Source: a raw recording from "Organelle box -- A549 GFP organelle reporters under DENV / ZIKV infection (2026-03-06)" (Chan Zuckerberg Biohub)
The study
Live A549 human lung adenocarcinoma cells, each well carrying one GFP-tagged organelle marker, were imaged in 3D every 6 h on a spinning-disk confocal, in two uninfected wells, a Dengue-virus well and a Zika-virus well per marker.

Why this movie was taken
It is one of 8 Zika fields in a collection recording organelles and cell shape during infection; it was not chosen for what it shows. Left: GFP-tagged MAP4, a microtubule marker (archive's maximum projection, which may not span the cells' whole depth; gamma 0.7, fixed contrast, brightest parts can saturate). Right: label-free phase, one plane. 0.353 µm per pixel, so each panel is about 210 µm wide. Four frames, at 0, 6, 12 and 18 h after the first; filming began a few hours after virus was added, dose not given. The caption lists '1' under frames with no cells in focus, shown black; this is probably a count, and its position is not clear. No channel reports which cells are infected. Cells can move, divide or detach unseen between frames. No bleaching, drift or focus correction; fields of one well may overlap.

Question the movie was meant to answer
Do the MAP4 signal and the cells' shape or number change over 18 h in a Zika-exposed well, and does this differ from uninfected or Dengue fields?

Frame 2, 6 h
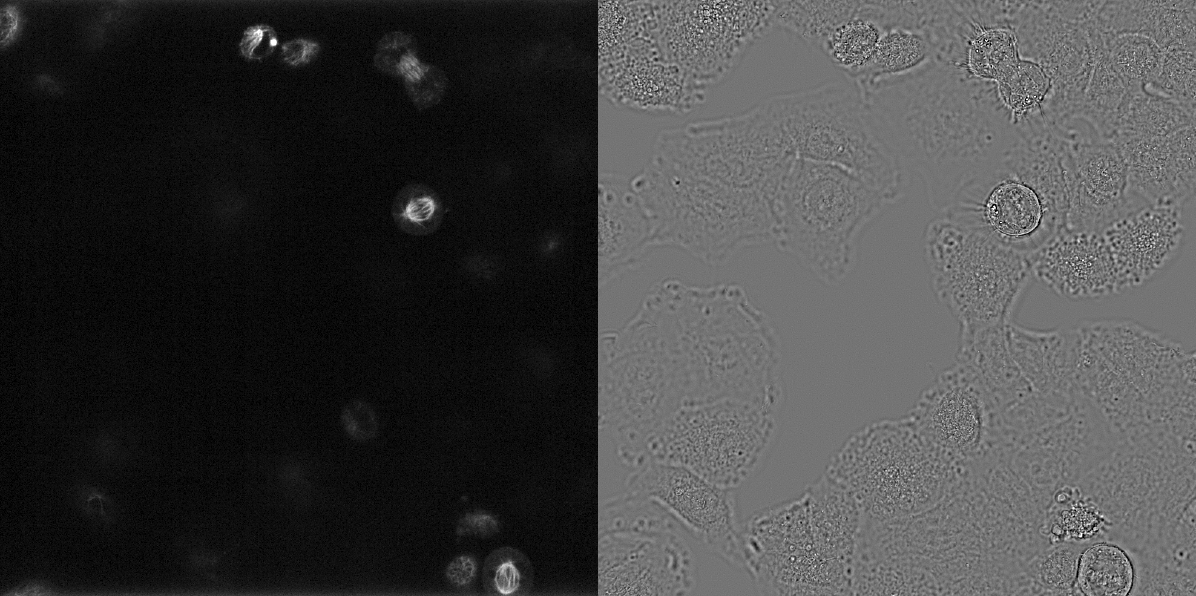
A549 cells are epithelial-like lung tumour cells that spread flat, adhere to neighbours and keep dividing. Microtubules carry their vesicles and position their organelles; at mitosis the cells round up and rebuild this network into a spindle that separates the chromosomes. MAP4 binds along microtubules and helps stabilise them, so its GFP tag reports where they are bundled. In other work, Zika virus replicates on ER-derived membranes and rearranges microtubules into a cage around them (in astrocytoma cells, PMC8699624); this experiment asks whether such changes, or cell loss, appear over hours.

At 6 h, the first view available, the culture is still proliferating, with four divisions in view. Two rounded cells hold compact bipolar spindles, with curved fibres converging on opposite poles and a few short astral microtubules, consistent with metaphase. Another cell is in late division: phase shows two lobes joined at a furrow, and MAP4 marks the bundled central spindle between them. A fourth is nearly finished: two small touching cells have rebuilt microtubules around dark nuclei, and the intense MAP4 dot between them is probably their midbody. Most cells remain spread in patches with bare substrate between them. Their MAP4 is faint because the projection here lies above them; other fields of this well show full interphase networks at 6 h. A small, granular, irregular cell near the lower spindle may be dying. Nothing here identifies infected cells, and these divisions show no evident viral effect.

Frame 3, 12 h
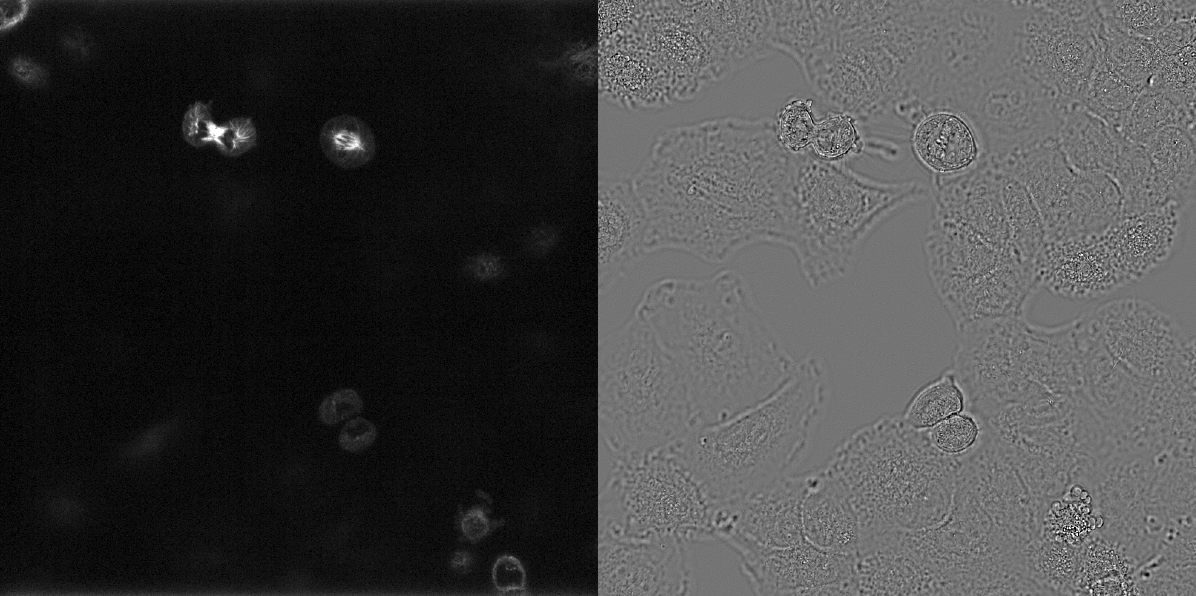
The culture keeps cycling, with new cells in mitosis while those dividing at 6 h have moved on. Mitosis usually takes about an hour, so these are probably different cells. One pair is in cytokinesis: MAP4 is concentrated on the compacted midzone bundle between the lobes, and microtubules fan through each daughter around a dark area, probably the reforming nucleus. A nearby rounded cell has a bipolar spindle with astral microtubules reaching toward its cortex, in metaphase or early anaphase. Bordering the bare gap, two small abutting cells with faint MAP4 now sit where one compact cell was, probably its daughters.

The granular cell lower down has become a cluster of blebs, strengthening the case for death, although MAP4 still forms a small ring inside it. Beside it, where a metaphase spindle stood, MAP4 now outlines a spindle-free ring about 11 by 13 µm across, and phase is granular there. Mitotic exit is the simpler reading: uninfected cells of this experiment show the same shell of interphase microtubules around a dark nucleus of about this size. The granular texture leaves cell damage possible. Most spread cells persist, so there is no broad cell loss, and nothing ties this death to Zika.

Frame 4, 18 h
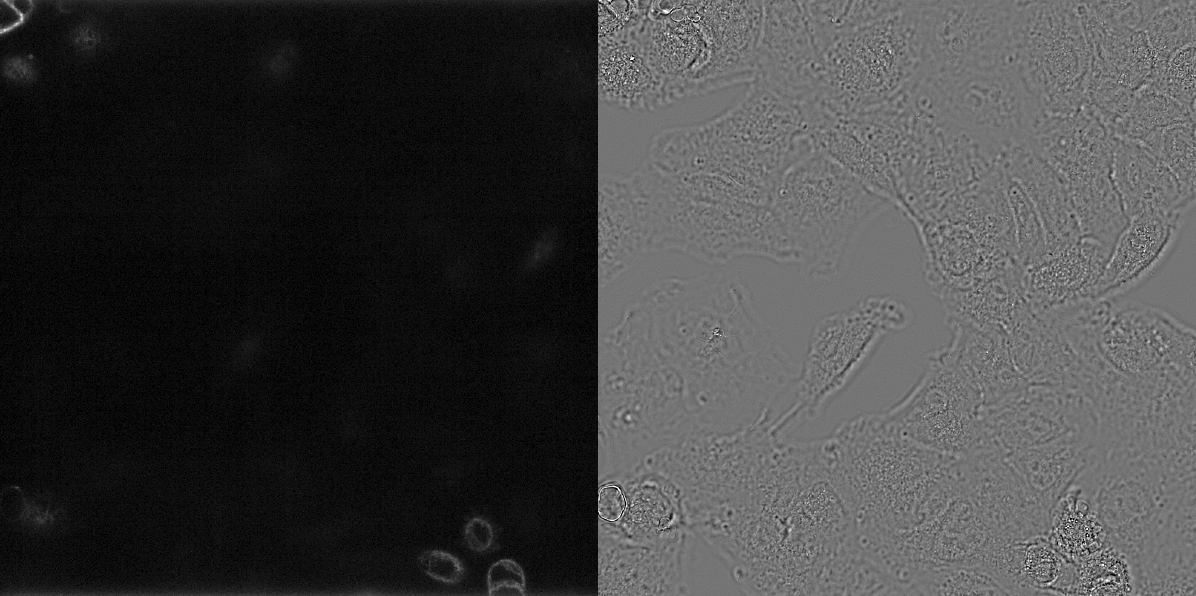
The cells dividing at 12 h have left mitosis, and no spindle or midzone bundle remains in view. Flat cells now occupy the sites of the cytokinesis pair and the metaphase cell, so their progeny probably re-adhered and dispersed their microtubules into interphase arrays below the projection; microtubule loss need not be invoked. The small abutting pair is also gone, and spread cells now line that edge. An elongated cell stands in the bare gap with a broad front and a thin tail trailing toward the lower-left patch. It probably migrated from that patch's edge, about 47 µm (8 µm per hour) if it is the spread cell that lay there at 12 h.

New, sharply bounded compartments appear in phase beside granular cells at the upper left and at the lower-left edge, where MAP4 arcs around one. They are probably vacuoles or rounded, damaged cells: other fields of this Zika well also show many such compartments at 18 h, whereas two uninfected fields do not, and Zika vacuolates some other cells (myoblasts, PMC7508361). Around the persistent blebbed cluster, three MAP4 rims enclose dark interiors, one crossed by a septum. Such rims, even divided ones, surround nuclei in uninfected cells, so they fit interphase cells as well as swollen ones. Most cells remain attached, and infection is unmarked.

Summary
A549 cells spread flat in cohesive patches, round up to divide, then flatten again. Microtubules are rebuilt at each step, and MAP4 reports where they are bundled. At 6 h, the first usable view, MAP4 marks two metaphase spindles, the central spindle of a dividing cell, and a nearly separated pair with a probable midbody. By 12 h those divisions are over, and other cells are in mitosis: one pair is in cytokinesis with a dense midzone bundle, and a neighbour has a bipolar spindle. By 18 h no spindle or midzone remains. Flat cells occupy those sites, probably progeny that re-adhered, while an elongated cell stands in the bare gap.

A granular cell seen at 6 h becomes a blebbed cluster by 12 h and persists, probably dying. Beside it, where a spindle stood at 6 h, MAP4 outlines a nucleus-sized dark interior at 12 h, and three such rims are present at 18 h. Sharply bounded compartments appear at the upper left and lower left at 18 h. Most other cells stay attached.

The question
Partly. Within this field, bright spindles and midzones at 6 and 12 h are absent at 18 h. The interphase network cannot be judged, because this field's projection lies above the flat cells: MAP4 covers only 1 to 3% of it, against roughly 24 to 41% in five other fields of the experiment at 6 to 18 h, including two from this same well. The faintness is therefore not a Zika effect. Rims around dark interiors are not a viral sign either, since uninfected cells show them around nuclei. Cell shape changes through division, re-spreading, local blebbing and probable migration. Number shows no broad loss, but cells were not tracked. In other work, A549 layers infected at one virus per cell begin to deteriorate only around 24 h (PMC9431523).

The clearest difference lies in the phase view at 18 h. Two other fields of this well fill with large, sharply bounded compartments, and strongly refracting area rises from 1.2% to 2.6–2.9%; two uninfected fields end near 1.4% and one Dengue field at 1.7%, with few or none. This field shows a milder version, at two sites. With one Zika well and one Dengue well, and infection unmarked, the cause is unproven.

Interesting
1. Sharply bounded compartments appear between 12 and 18 h beside granular cells, and MAP4 arcs around one. Vacuoles pushing microtubules outward would fit, as in Zika-infected myoblasts (PMC7508361), and similar compartments crowd other fields of the well but not two uninfected fields. Confidence is moderate for a change linked to the Zika well, low for its nature; rounded or dying cells could look similar. Test with ER and nuclear markers and viral-antigen staining.

2. Recognisable divisions fall from four at 6 h to two at 12 h and none at 18 h. Chance is the simplest reading: mitotic cells also fall to none in an uninfected field, and another field of this Zika well still has an apparently mitotic cell at 18 h. Test by counting phospho-histone H3 in infected and uninfected cells across many fields, with imaging every few minutes.

3. One cell occupies the gap alone at 18 h, its thin tail pointing to the lower-left patch. It probably left that patch's edge, where a spread cell lay at 12 h, about 47 µm away. Confidence is moderate. Test with frequent tracking plus viral staining.

